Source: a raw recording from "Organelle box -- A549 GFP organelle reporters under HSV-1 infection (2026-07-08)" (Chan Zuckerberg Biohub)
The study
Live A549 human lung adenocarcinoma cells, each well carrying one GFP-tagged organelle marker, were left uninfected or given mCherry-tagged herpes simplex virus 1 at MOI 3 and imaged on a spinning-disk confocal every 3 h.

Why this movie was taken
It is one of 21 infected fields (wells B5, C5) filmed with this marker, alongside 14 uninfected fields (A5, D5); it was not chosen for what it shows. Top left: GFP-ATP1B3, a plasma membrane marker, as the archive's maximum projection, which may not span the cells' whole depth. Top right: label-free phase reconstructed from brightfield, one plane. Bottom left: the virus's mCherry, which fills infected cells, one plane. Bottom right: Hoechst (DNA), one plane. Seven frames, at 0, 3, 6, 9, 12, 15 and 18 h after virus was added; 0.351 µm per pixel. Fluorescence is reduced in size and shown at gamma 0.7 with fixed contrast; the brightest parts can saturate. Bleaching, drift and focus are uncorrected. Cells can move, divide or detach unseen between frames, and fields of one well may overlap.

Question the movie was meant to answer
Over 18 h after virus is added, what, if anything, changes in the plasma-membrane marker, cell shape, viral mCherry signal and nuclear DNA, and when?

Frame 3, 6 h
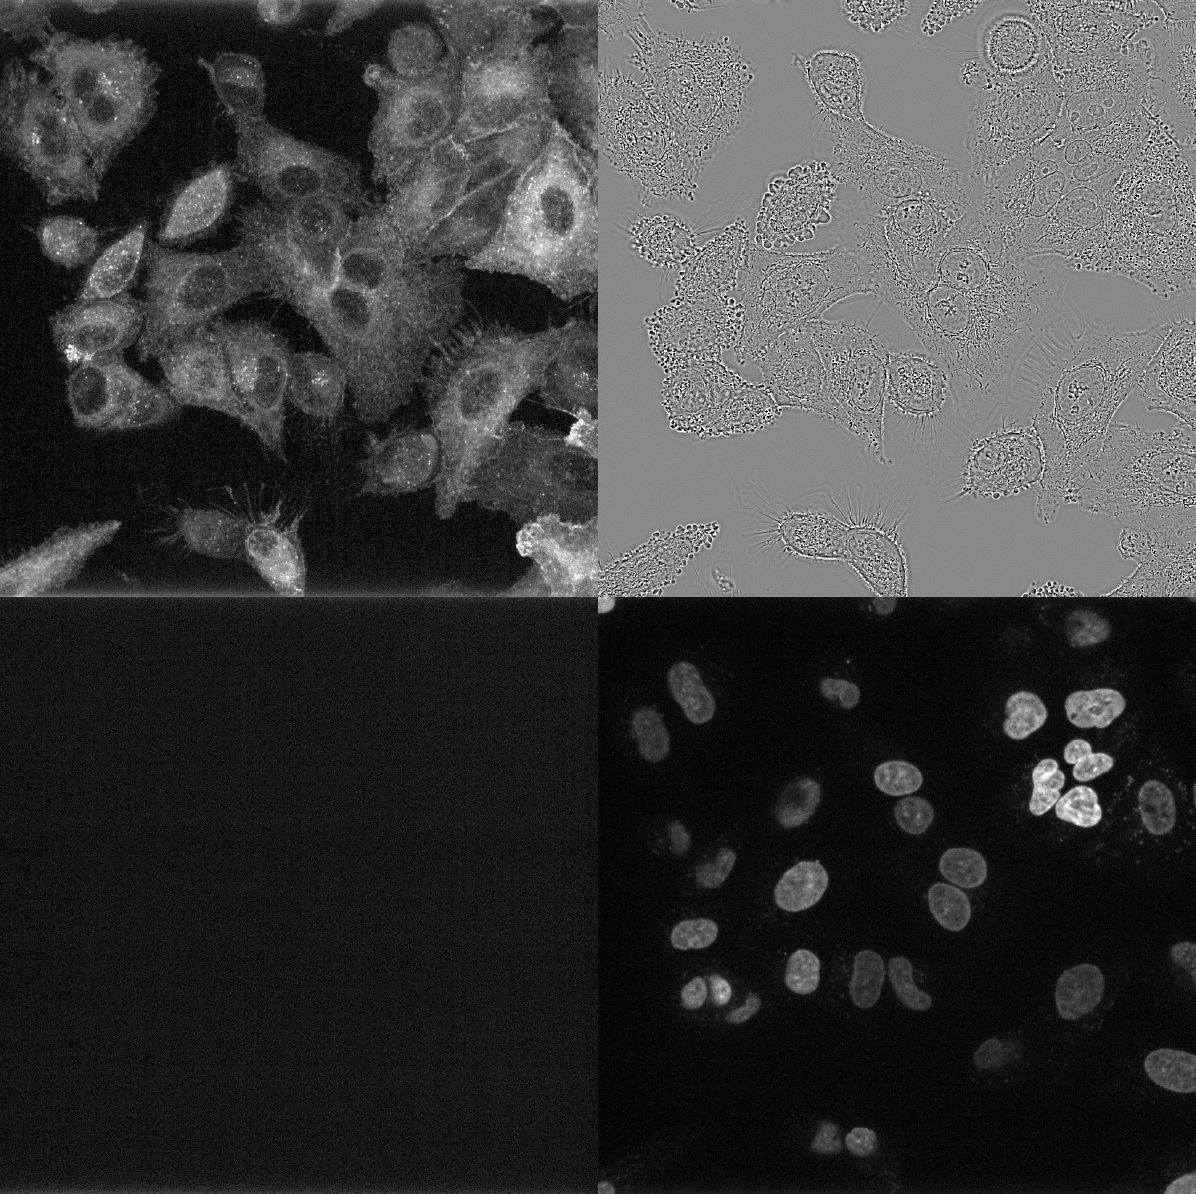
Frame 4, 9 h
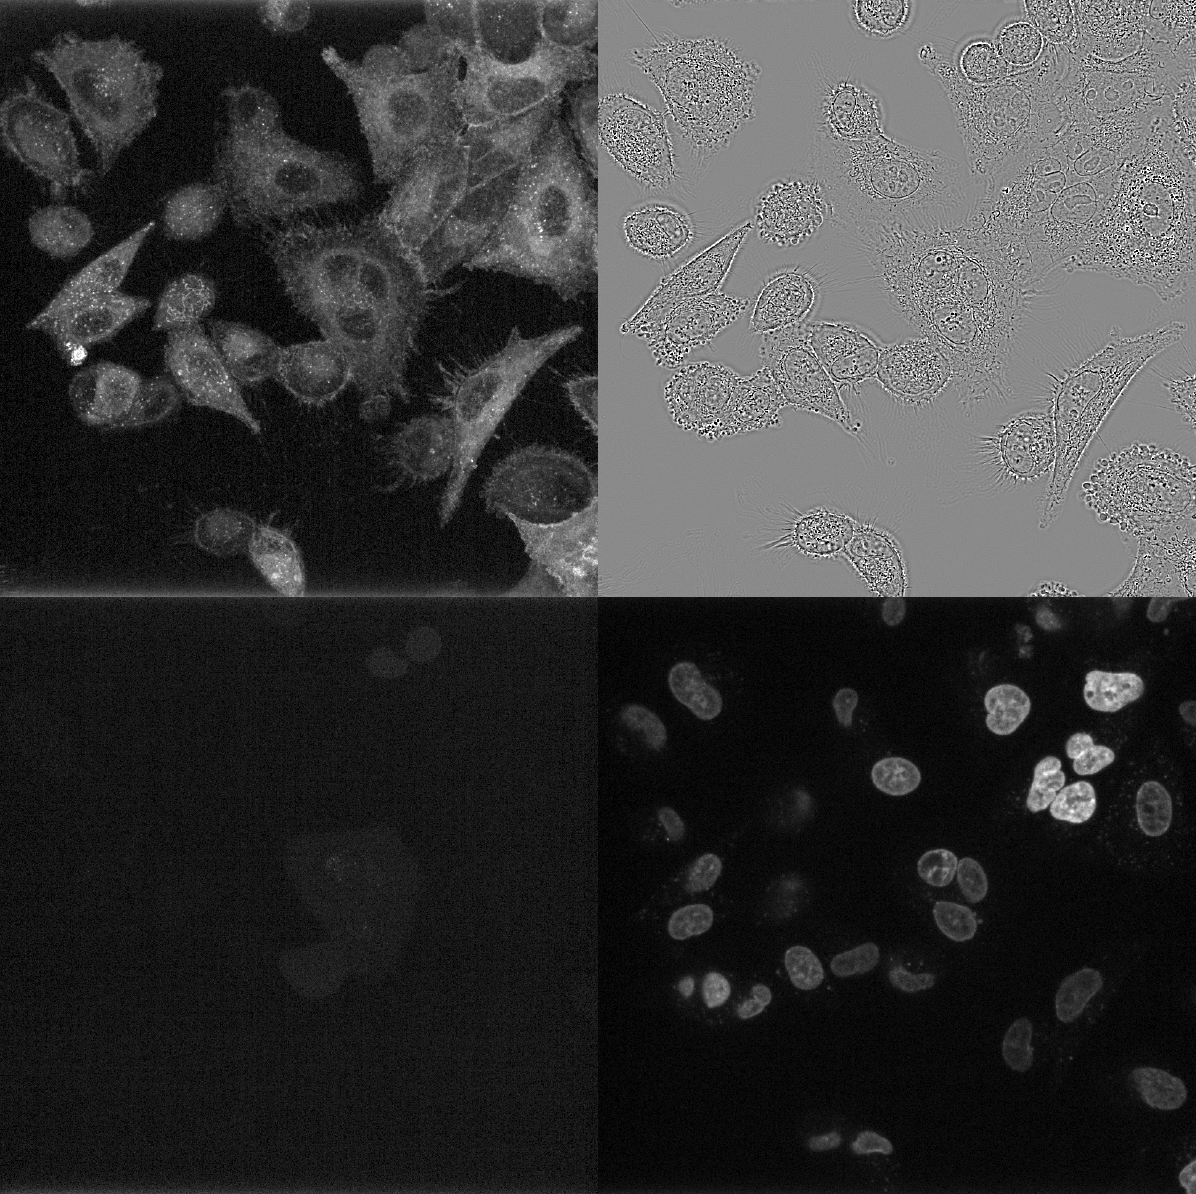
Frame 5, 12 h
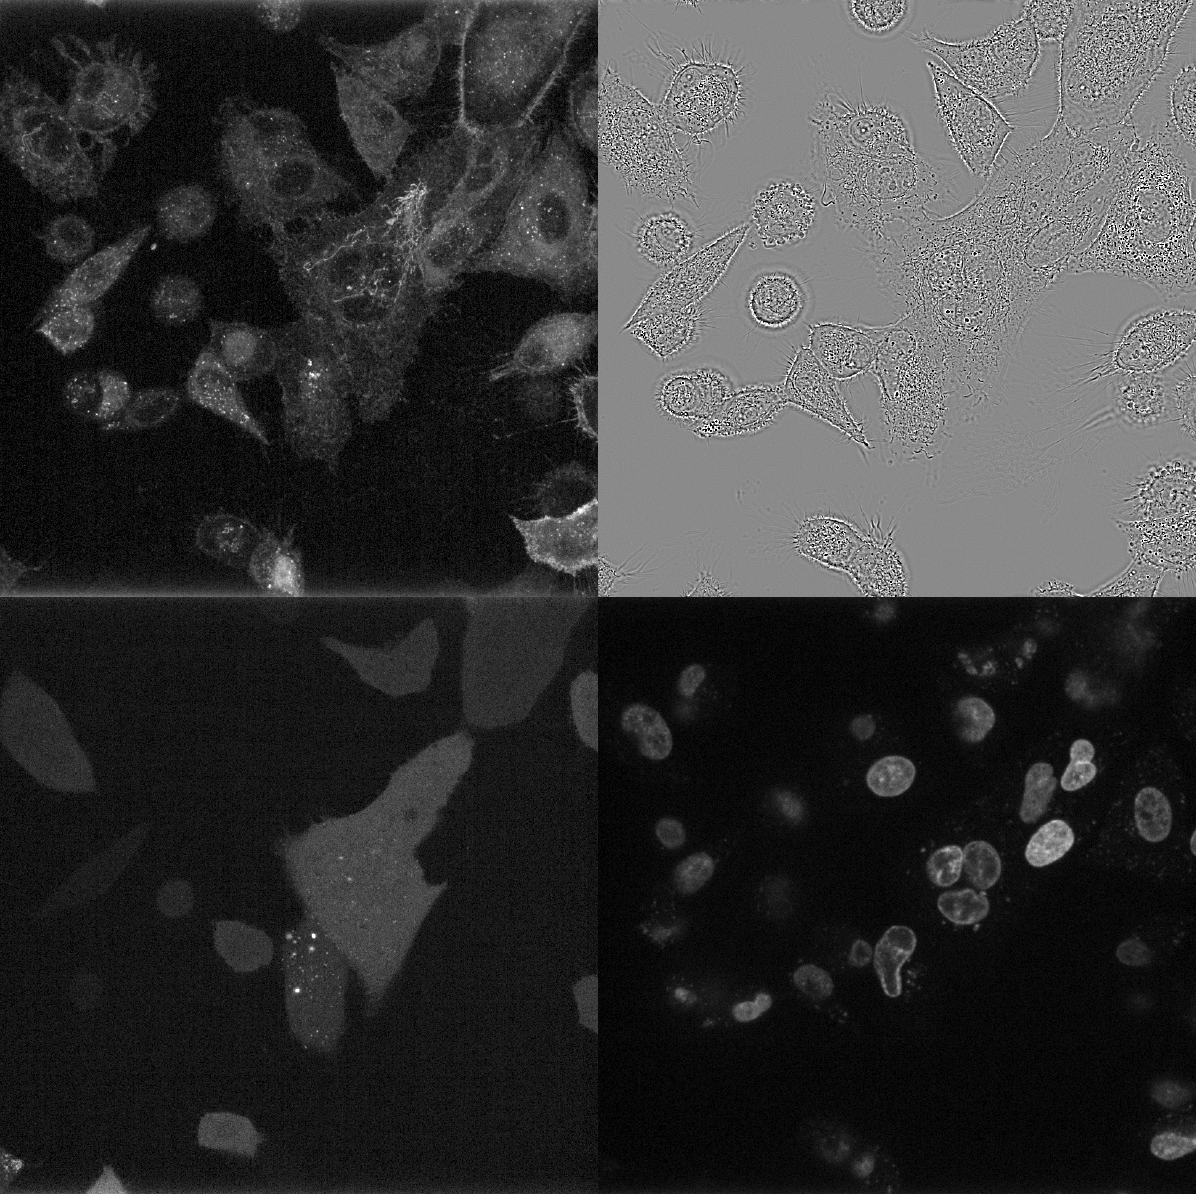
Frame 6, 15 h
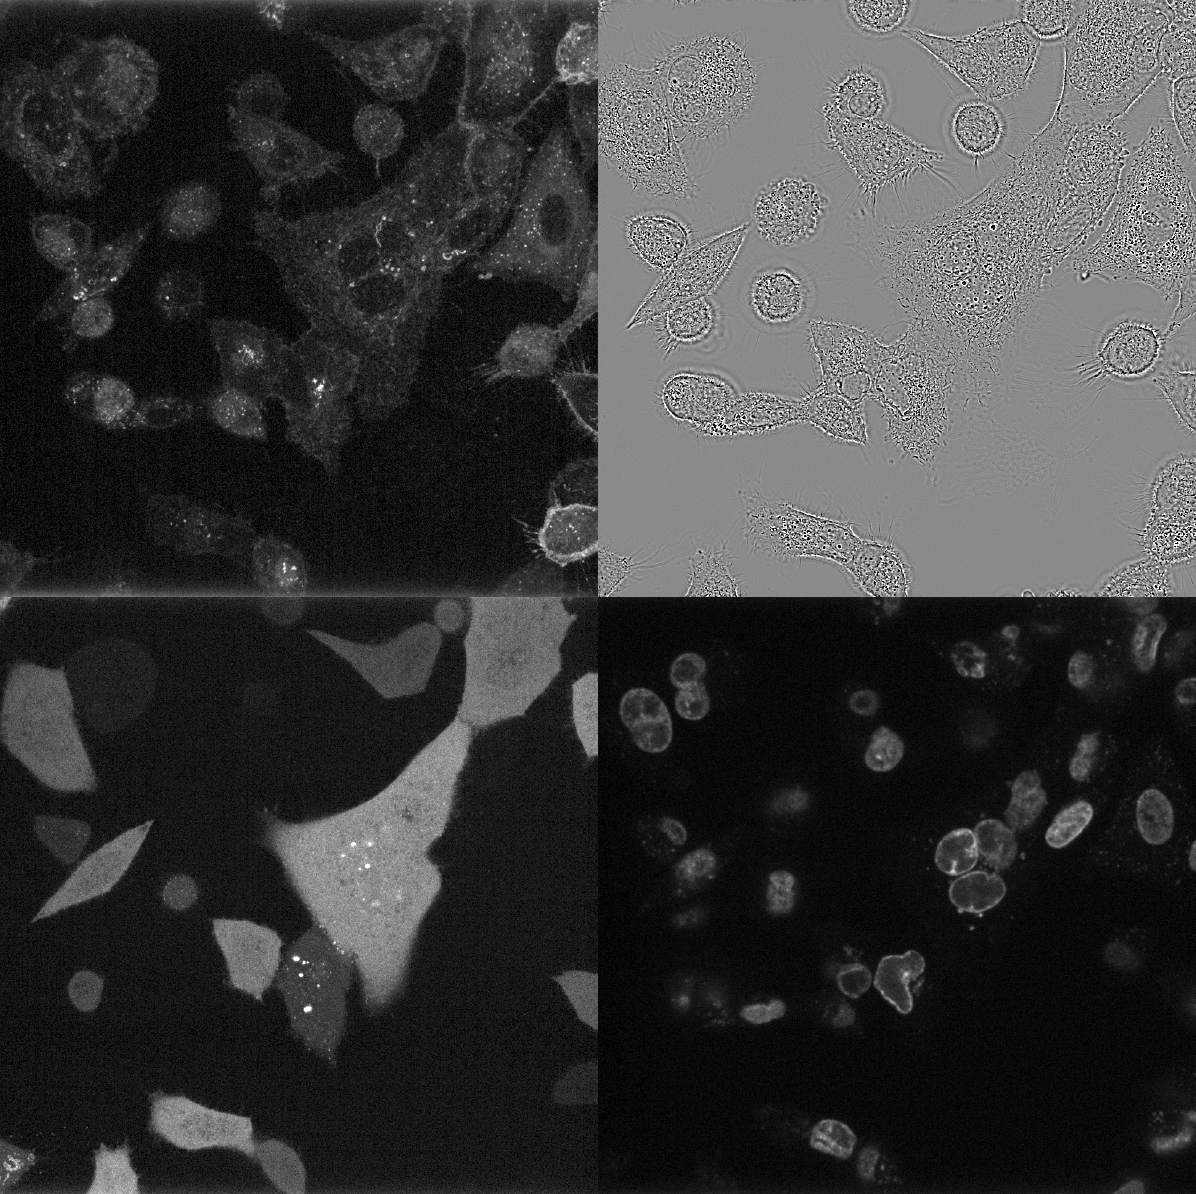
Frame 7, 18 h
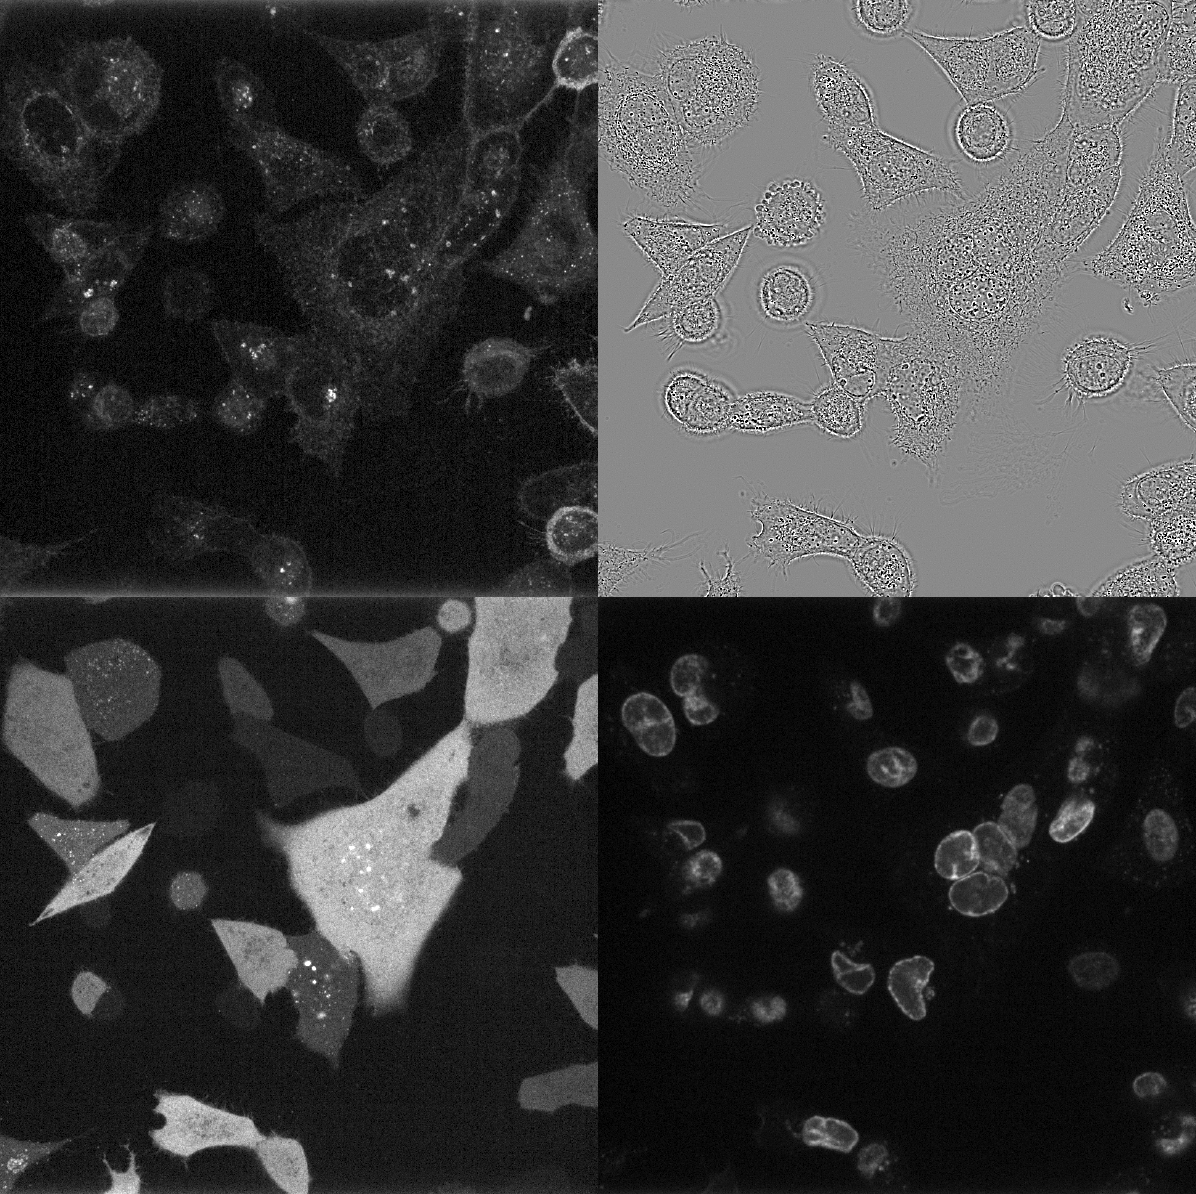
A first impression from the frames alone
Contraction before the reporter, followed by re-spreading as mCherry rises. Seen: by 6 h, with mCherry at background, many cells contract onto ATP1B3-positive retraction fibres. From 12 to 18 h several of them (left-edge cell, upper-left disc, one of the lower pair, a lower-right cell) flatten as mCherry appears or brightens, while the spindle contracts to a ball and stays negative. Established: immediate-early viral proteins can act before a reporter is visible, and ICP0 can dismantle microtubules. Inference: an early viral or inoculum-triggered programme weakens adhesion, and a later infected state restores spreading. Re-spreading is less expected than steady rounding during lytic infection.

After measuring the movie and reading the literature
Infected cells shrink, then some spread out again
Lung cells given herpes simplex virus pull in before the virus's red marker is visible, and in a hand-picked set of 12 cells, 4 were measured first shrinking and then flattening out again around the time the marker appeared, while 4 others did not spread after it.

The test that would settle this, contracted cells that stay negative against contracted cells that turn positive, could not be completed: the automatic attempt kept no negative cells. What follows is a description of a subset of cells.

A549 cells given mCherry-tagged HSV-1 pull in before the reporter is visible. In the main movie the phase footprint falls from 0.715 of the field at 3 h to 0.661 at 6 h and 0.564 at 9 h, while mCherry-positive area is 0 at 6 h and 0.01 at 9 h. Four of four infected fields lose footprint; two of two uninfected fields gain it under the same imaging. Light damage is therefore unlikely; an effect of the inoculum is not excluded.

Some cells then enlarge. Of 12 hand-picked cells, 4 were measured shrinking and then growing, 4 growing without a clear measured fall, and 4 did not re-spread. The left cell of the lower pair goes from 730 to 483 µm2, is mCherry-positive at 12 h while compact (523), and reaches 846 by 18 h. The upper-left disc goes from 1327 to 696 and back to 983 in the frame where mCherry appears. Frames are 3 h apart, so order within that time is unknown.

This is not a rule. Among 28 automatically linked onset objects the median area changes by 3% in the next 3 h; 10 grow by more than 15% and 6 shrink by more than 13%. Pooled edge change in positive regions is +0.8, +2.3 and +4.1% over the last three intervals, against -15.6, -12.8 and -8.4% in negative regions. Single fields are mixed, positive regions still lost edge at 6-9 h, and a floor effect (cells already shrunken) could give the same contrast. Ball E enlarged slightly while negative, and a negative cell in B5_0 changed shape by 18 h.

Could the image processing produce it? The GFP maximum projection fades and was not used. Phase and mCherry are single planes with uncorrected focus, so outlines depend on height. The phase halo enlarges rounded cells, which works against seeing re-spreading. The lower-pair cell, left-edge cell and H grow in both phase and mCherry outline, making a focus artefact unlikely but not impossible.

The first reader's interpretation is partly supported: shrinkage before the reporter and later re-spreading in a subset are seen. That an early viral programme weakens adhesion and a later one restores it is untested.

No paper comes with the data. The nearest result is vaccinia contraction and re-spreading (PMC5425256). HSV-1 pUL7-pUL51 is known to hold focal adhesions (PMC5215335), a possible cause. What is left as new is this sequence in some HSV-1-infected A549 cells.

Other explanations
1. Floor effect (about 35% as the reason for the edge result; not excluded). Positive cells may have stopped losing edge because they had already shrunk, while negative regions still hold cells yet to shrink. It explains the end of shrinkage, but not the 4 measured cells that enlarge.

2. Selection: healthier cells both stay adherent and make more mCherry, with no switch (about 25%). For: many onset cells do not grow. Against: the same cells first shrink and then enlarge. My earlier support for it, that round cells stay dim (11-19), does not hold: those masks include the phase halo, and core values reach 52 in B5_0 ball a and 29 in D.

3. Recovery from the inoculum or a medium change (about 12%). For: shrinkage starts by 6 h without mCherry; handling of the uninfected wells is not stated. Against: negative regions still shrink at 15-18 h.

4. Optical coupling or focus: flattening brings cytoplasm into the single mCherry plane (about 7%). Against: balls are visible in mCherry, and the lower-pair cell and H are positive while compact.

5. Bleaching (about 3%). The shape change is in label-free phase.

6. Fusion. It may explain part of the central giant cell (inference), not the isolated cells.

7. Mitotic rounding. No mitotic figures in the cells shown in a check, and the lower-pair cell stays small from 6 to 12 h.

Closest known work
Nearest: PMC5425256 (passages opened). Vaccinia makes HeLa cells contract within hours; contraction is greatest near 3 h 40 min, then cells re-spread as viral F11 is lost. Same two-phase shape change. What is left as new here is only the virus and cell type (HSV-1, A549) and the timing relative to a reporter, in a subset of cells.

Also:
- PMC5215335 (opened): HSV-1 pUL7-pUL51 sits at focal adhesions and keeps infected cells attached; deletion mutants are smaller and rounder at 8-16 h. A candidate mechanism, but fixed time points show maintenance, not shrinkage followed by re-spreading.
- PMC6249643 (opened): volume shrinkage and recovery in vaccinia but not HSV-1 or rhinovirus; it cites early rounding and late flattening with vaccinia. HSV-1 cytopathic effect from 8-10 h in HeLa. Volume, not footprint aligned to a reporter.
- PMC13431605 (opened): HSV-1 F-actin rises at 6 h and falls at 12-24 h, linked to US3. No single-cell area over time in the passages read.
- PMC5850386 (review, opened): US3-dependent stress-fibre loss and protrusions; no re-spreading in the passages read.
- PMC8310316 (opened): live HSV-1 plaque assay of chromatin and membrane integrity.

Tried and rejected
- Not achieved: contracted negative cells as comparators. The automatic track of isolated phase objects kept 6 intervals, 0 negative, with ratios 0.83-1.08 and none growing by more than 10%.
- Rejected: a pixel-wise split giving newly positive regions +19% and +29%. An already positive cell moving into empty ground was counted as newly positive. Object-level classes gave +0.6% and +4.3%.
- Withdrawn: that round positive cells stay dim. The mask included the halo; core values are higher.
- Withdrawn: that edge loss stops in every field. The pooled result holds; by field it is mixed.
- GFP footprint was not used for the conclusion, because the marker fades.
- Merged mCherry objects were left out of the ratios; mis-splits remain.
- Not run: the other 17 infected fields, UV-inactivated or mutant virus.
- Ten literature searches found no HSV-1 report of this sequence. Not exhaustive.

